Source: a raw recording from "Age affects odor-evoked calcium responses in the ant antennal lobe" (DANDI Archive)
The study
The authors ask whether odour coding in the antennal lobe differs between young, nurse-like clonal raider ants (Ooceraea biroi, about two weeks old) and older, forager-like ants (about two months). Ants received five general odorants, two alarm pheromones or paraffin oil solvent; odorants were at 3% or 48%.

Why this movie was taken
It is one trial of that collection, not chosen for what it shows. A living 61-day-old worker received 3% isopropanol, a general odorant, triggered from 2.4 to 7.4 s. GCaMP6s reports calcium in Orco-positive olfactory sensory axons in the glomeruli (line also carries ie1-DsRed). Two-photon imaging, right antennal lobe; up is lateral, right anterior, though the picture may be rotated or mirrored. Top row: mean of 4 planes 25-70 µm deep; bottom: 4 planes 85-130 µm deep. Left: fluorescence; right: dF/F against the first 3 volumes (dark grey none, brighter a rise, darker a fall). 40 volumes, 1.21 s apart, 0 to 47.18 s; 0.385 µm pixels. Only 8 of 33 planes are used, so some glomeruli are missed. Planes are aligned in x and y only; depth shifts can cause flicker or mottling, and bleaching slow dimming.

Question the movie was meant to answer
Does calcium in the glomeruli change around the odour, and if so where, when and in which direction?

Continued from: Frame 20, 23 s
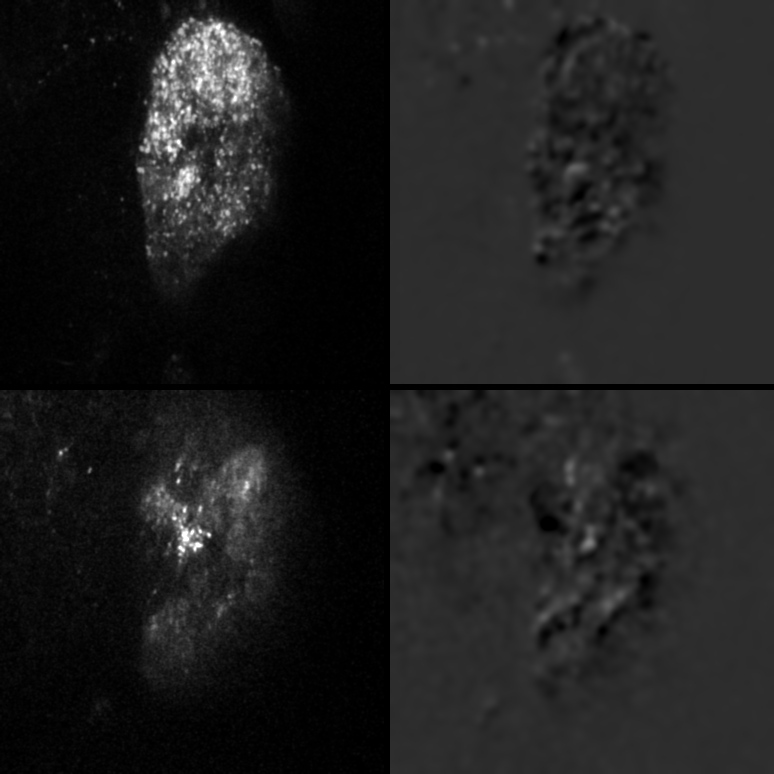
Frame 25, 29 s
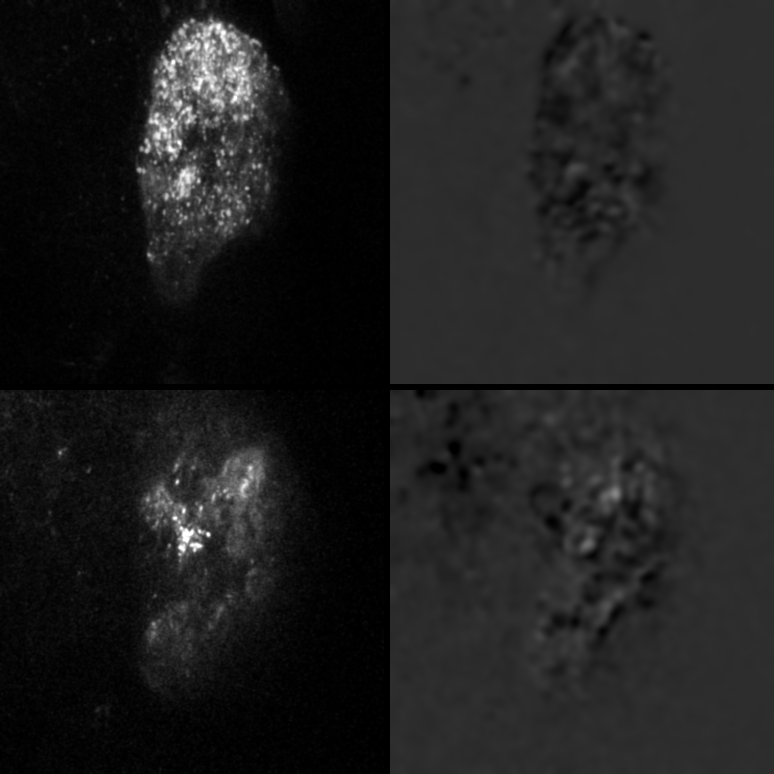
The deep lobe probably enters a new depth or tilt after one more brief swing, about 17 s after the isopropanol trigger ended. The lateral patch flares strongly at 24 s, mainly at one punctum, as the medial bright rims give way to dark spots. By 25 s the patch is largely gone and a rim has returned. Indicator decay could account for a fall of this size, but the tissue outside the lobe also slides laterally by about 1 µm with the flare and back with its loss, which favours movement. A flare only about 2 s after the last one weakens the slow rhythm I guessed at 22 s.

The anterolateral territory does not darken with this flare. Instead it brightens from 25 s into streaks and a curved rim that persist at 29 s, which argues against lasting inhibition there or inhibition driven by the patch's axons. Renewed axonal calcium could contribute, but the central spot also splits into a ring-like outline and the posterior threads turn uniformly dark, so displaced tissue fits better. The shallow axons show edge-like streaks at 28 s that soften by 29 s, without a glomerular rise.

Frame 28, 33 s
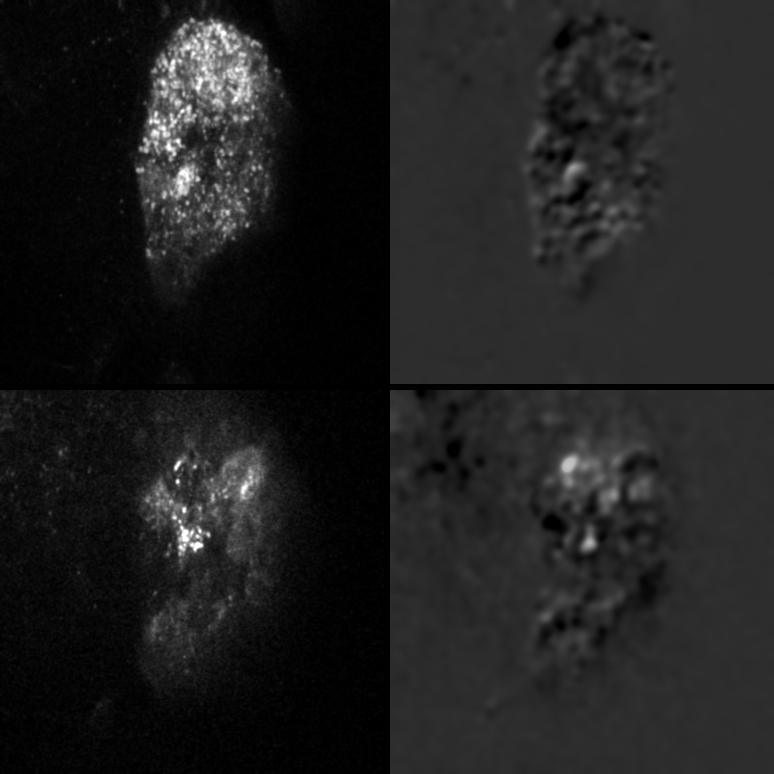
The deep lobe probably drifts back toward the depth or tilt that reveals the lateral patch, about 25 s after the isopropanol trigger ended. A faint patchy halo forms there at 30 s, gains puncta by 31 s, then flares mainly at one punctum at 33 s. This stepwise build-up would also suit calcium accumulating in a few spontaneously firing axons. But the dark spot posteromedial to the patch deepens in the last step, and the medial bright rims, prominent at 31 s, weaken, the same exchange seen at 22 and 24 s.

The anterolateral territory again does not darken as a whole with the patch. A rounded, roughly glomerulus-sized part stays brighter at 31-33 s, capped by a dark crescent on its lateral side. Some axonal calcium is possible, but the pairing suggests a glomerular border sliding. The central spot is compact again and the posterior threads stay dark. In the shallow axons, a central bright spot beside a dark one flickers with the mottling, without a convincing response.

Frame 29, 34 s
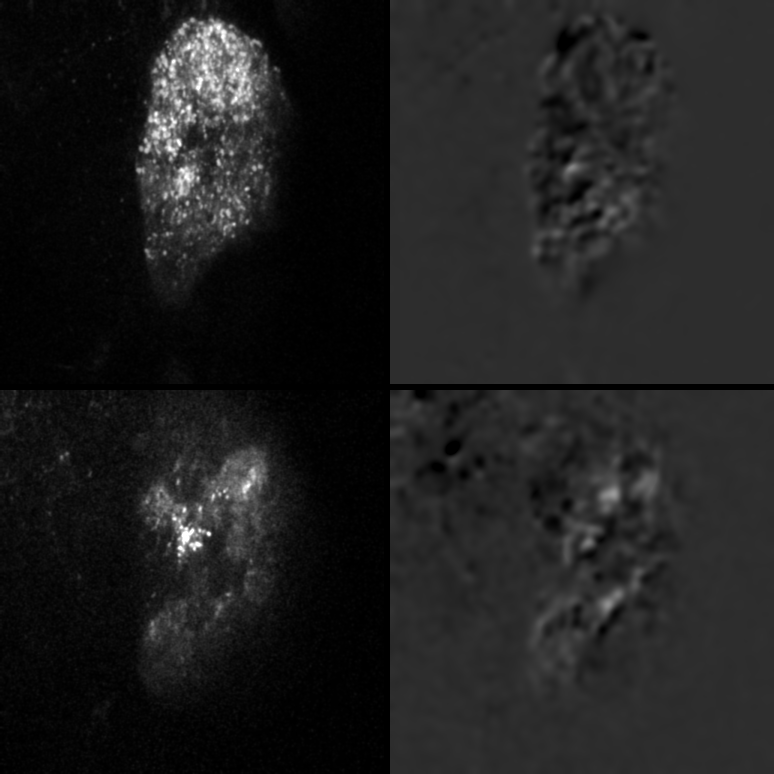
The deep lobe probably swings out of the position that reveals the lateral patch, about 27 s after the isopropanol trigger ended, so its stepwise build-up was not sustained calcium accumulation. In the raw GCaMP6s signal, a small arc of puncta at the patch is about twice its resting brightness at 33 s and is back at or slightly below rest one volume later. Axons falling silent could dim, but GCaMP6s rarely clears that completely in about a second, so a beaded axon bundle or glomerular edge moving partly out of the planes fits better. The tissue outside the lobe slides medially by about 1 µm in the same step.

The neighbouring changes agree: the dark spot posteromedial to the patch weakens, the dark area at the anteromedial margin lightens, and the oblique medial rim returns with darkening on its medial side. The central spot loses strength and gains streaky outlines.

Two small anterolateral territories stay bright through the swing, so their signal is at least partly independent of the patch. Slow spontaneous calcium is possible there, but the lateral dark crescent persists too, favouring lasting displacement. The shallow axons only reshuffle their mottling.

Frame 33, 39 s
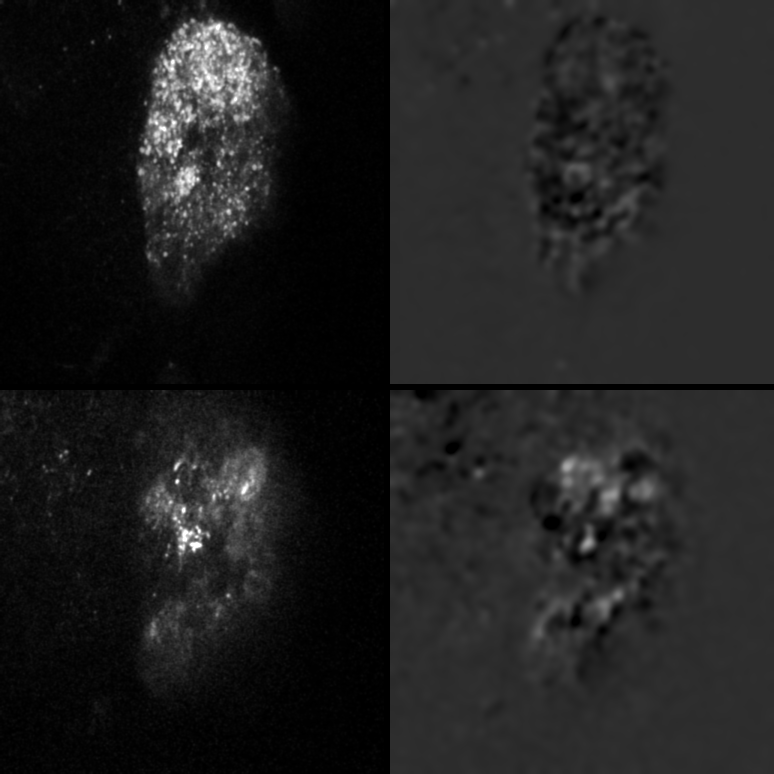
The deep lobe probably slides slowly back toward the position that reveals the lateral patch, about 32 s after the isopropanol trigger ended, too late for a simple odour-on response. A faint halo appears at 35 s, becomes a patchy area by 36 s and strengthens through 39 s, when the small arc of raw GCaMP6s puncta is well above its resting brightness again. Spontaneous firing could load these axon terminals gradually, but the dark spot posteromedial to them sharpens by 36 s and persists, while the central spot becomes compact, repeating the earlier linked pattern.

One link weakens: the oblique medial rim dims at 35-36 s but remains beside the bright patch at 39 s, so my patch-for-rim exchange was too strict. The tissue outside the lobe also shows little sideways shift during this build-up. Different parts of the lobe may move somewhat independently, or some patch calcium may be real. The anterolateral territories and dark crescent persist, as lasting displacement predicts. The shallow axons look darker in places and still mottled, without a glomerular rise.

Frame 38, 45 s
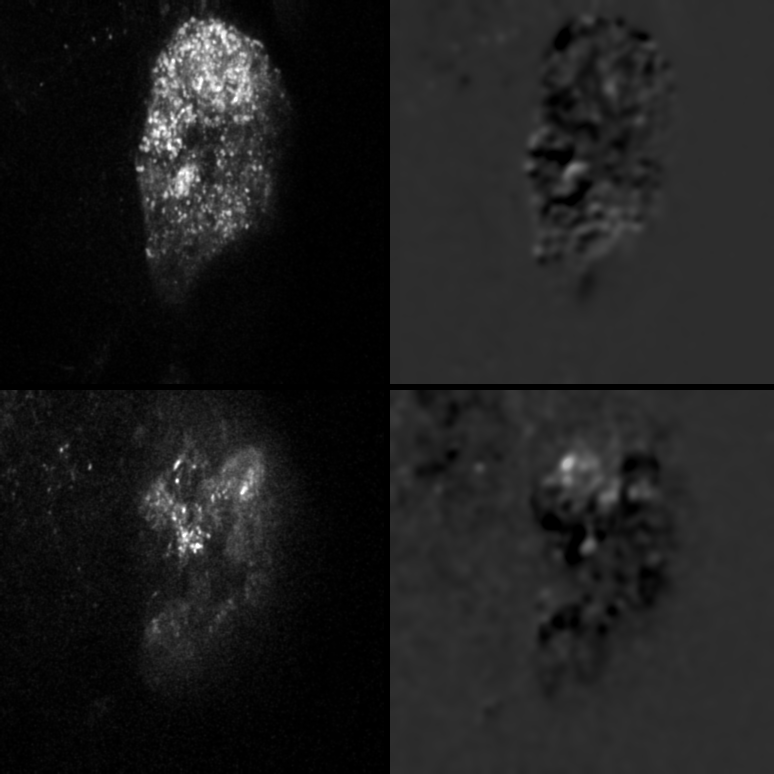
The deep lobe probably swings away from and then back to the position that reveals the lateral patch, about 38 s after the isopropanol trigger ended. The patch breaks into faint streaks at 40 s, rebuilds from 41 s and flares at its usual punctum at 45 s. Meanwhile the oblique medial rim fades from 42 s and gives way to dark spots, so the patch-for-rim exchange I called too strict at 39 s largely holds again. The dark spots posteromedial to the patch enlarge, and the anterior margin darkens. Tissue outside the lobe slides laterally by about 1.5 µm between 42 and 45 s. Spontaneous calcium entry could add to the patch, but would not explain these linked changes.

A rounded medial territory brightens diffusely at 40 s, resembling a weak glomerular rise of under 10%, but is mostly reduced to a thin rim one volume later. A small spontaneous calcium event is possible; a brief shift of the territory through the planes fits the remaining rim better. The shallow axons develop a curved bright edge between dark patches posteriorly, again favouring displacement. The sampled axons still show no convincing odour response, though movement could hide a weak one.

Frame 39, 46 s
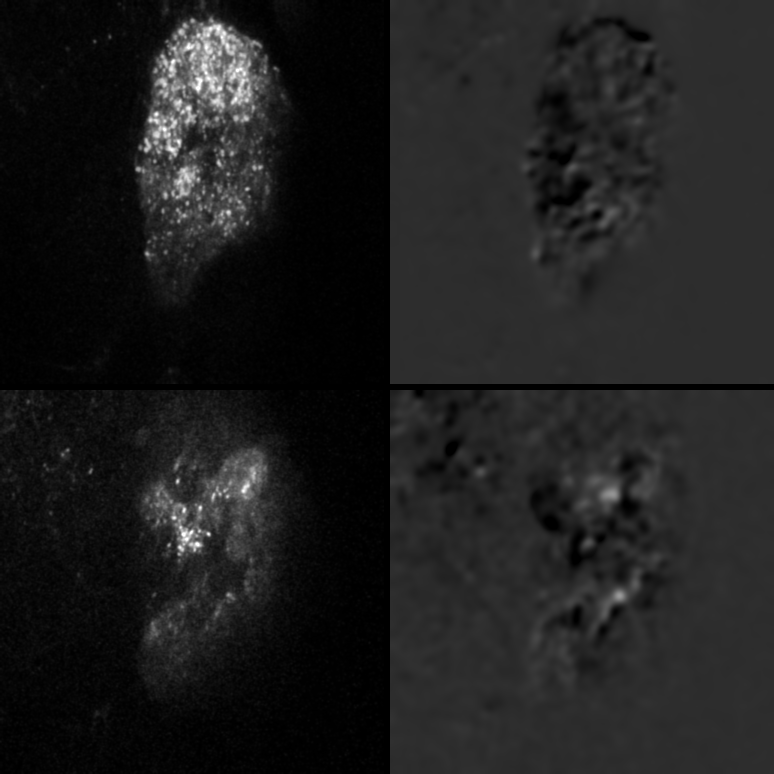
The deep lobe probably swings out of the position that reveals the lateral patch once more, about 39 s after the isopropanol trigger ended, so the flare at 45 s does not look like an axonal burst. The patch's main punctum loses nearly all of its 57% rise and its small raw GCaMP6s arc returns to about resting brightness within one volume, faster than the indicator usually decays. In the same step the oblique medial rim returns with darkening on its medial side, the dark spots along the anterior margin largely clear, and tissue outside the lobe slides back medially by more than 1 µm, so the patch-for-rim exchange recurs with a visible shift.

The swing is not uniform. A spot just anteromedial to the patch strengthens from about 23% to 39% above baseline as the patch falls, while the dark spots posteromedial to the patch persist in part. Spontaneous calcium in that spot is possible, but so is local tissue deformation. In the shallow axons, the curved bright edge breaks up and posterior darkening remains, without a glomerular rise. This late reversal again shows that movement alone could produce changes approaching those during the odour.

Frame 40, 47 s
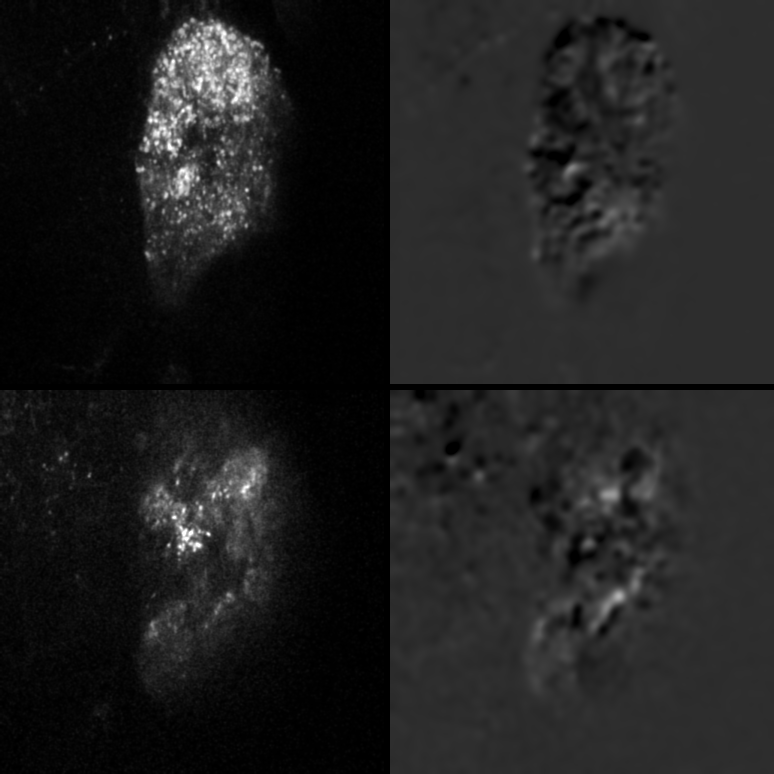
The deep lobe probably keeps sliding away from the position that reveals the lateral patch, about 40 s after the isopropanol trigger ended. The patch stays down and the dark spots posterior to it shrink, while the oblique medial rim lengthens with its dark medial border. A rounded medial territory gains a posterior rim and a faint fill; some spontaneous axonal calcium is possible, but the raw GCaMP6s outline also sharpens, as if its border entered the planes. The anterolateral territory again pairs a bright part with a dark lateral crescent. The shallow axons darken laterally and gain bright-dark edges posteriorly and medially, without a glomerular rise.

Over the whole trial, no sampled axon group shows a convincing rise or fall tied to isopropanol: the 4-5 s candidate faded during the odour and recurred long afterwards with linked darkening. A weak response hidden by movement, or one in unsampled glomeruli, remains possible.

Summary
Olfactory sensory neurons in the ant's antenna send Orco-positive axons to the glomeruli of the antennal lobe. An odorant that opens their receptor-Orco channels should drive spikes and calcium entry at the axon terminals, which GCaMP6s reports. At 0-2 s the terminals looked at rest, with dense punctate axons in the shallow planes and patchier innervation deeper. At 4-5 s, during isopropanol triggering, a deep lateral patch rose by about 75%, but threads outside the lobe brightened and slid laterally by about 1 µm, and neighbouring neuropil darkened. The patch collapsed at 6 s with the odour still on, as the outside tissue slid back. It returned near 10, 13-17, 22, 24, 33, 39 and 45 s, usually with darkening beside it, often in exchange for a bright medial rim, and in several flares with the same lateral slide. Anterolateral neuropil was mostly darker at 10-24 s, then partly brightened from 25 s. The shallow axons only reshuffled their mottling. Brain tissue moving in depth or tilt probably explains most of this, although axonal calcium may contribute.

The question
The movie answers this only partly. GCaMP6s signal does change around the odour: at 4-5 s a deep lateral patch and a small central spot rise, while nearby deep neuropil falls. The patch rise is the largest of the trial and the only strong one held for two volumes, so a brief real response is not excluded. It cannot be assigned to calcium, however. It faded at 6 s, before the trigger ended at 7.4 s, and five of the patch's seven volumes above 50% came long afterwards (16, 22, 24, 33 and 45 s; up to about 70%). Its height followed sideways shifts of tissue outside the lobe. In another ant given isopropanol, a patch in a similar place also rose at 4-5 s, but rose at least as much several times later. In a second isopropanol trial of this ant, the lateral region showed no clear rise at 4-5 s, though that brain moved too. I therefore see no convincing isopropanol rise or inhibition in the sampled glomeruli. A weak response hidden by movement, or one in unsampled glomeruli, remains possible.

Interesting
1. The lateral patch recurs irregularly. Its arc of puncta is faintly visible even at rest and brightens in place. It may be a beaded axon bundle or glomerular edge that body or gut movement brings nearer the centre of a plane (moderately likely), or one receptor-defined axon group that fires spontaneously, perhaps while the ant moves (less likely). Three-dimensional registration of all 33 planes against the ie1-DsRed signal, if it labels suitable structures, would help separate these.

2. The first abrupt displacement comes at about 4 s, close to the expected odour arrival. The ant may have reacted to isopropanol or to the airflow, or moved by chance; similar shifts later in the trial make chance plausible. Filming the body during repeated odour, paraffin oil and no-stimulus trials would test it.

3. Beaded threads outside the lobe brighten at 4-10 s, fade by 16 s and later mostly darken. They could be neurites expressing the indicator or autofluorescent tracheal branches; I cannot tell which. Their changes probably reflect movement, since they also shift sideways, but calcium in neurites is possible. GCaMP antibody staining, tracheal imaging and motion-corrected recordings could identify them and test for activity.

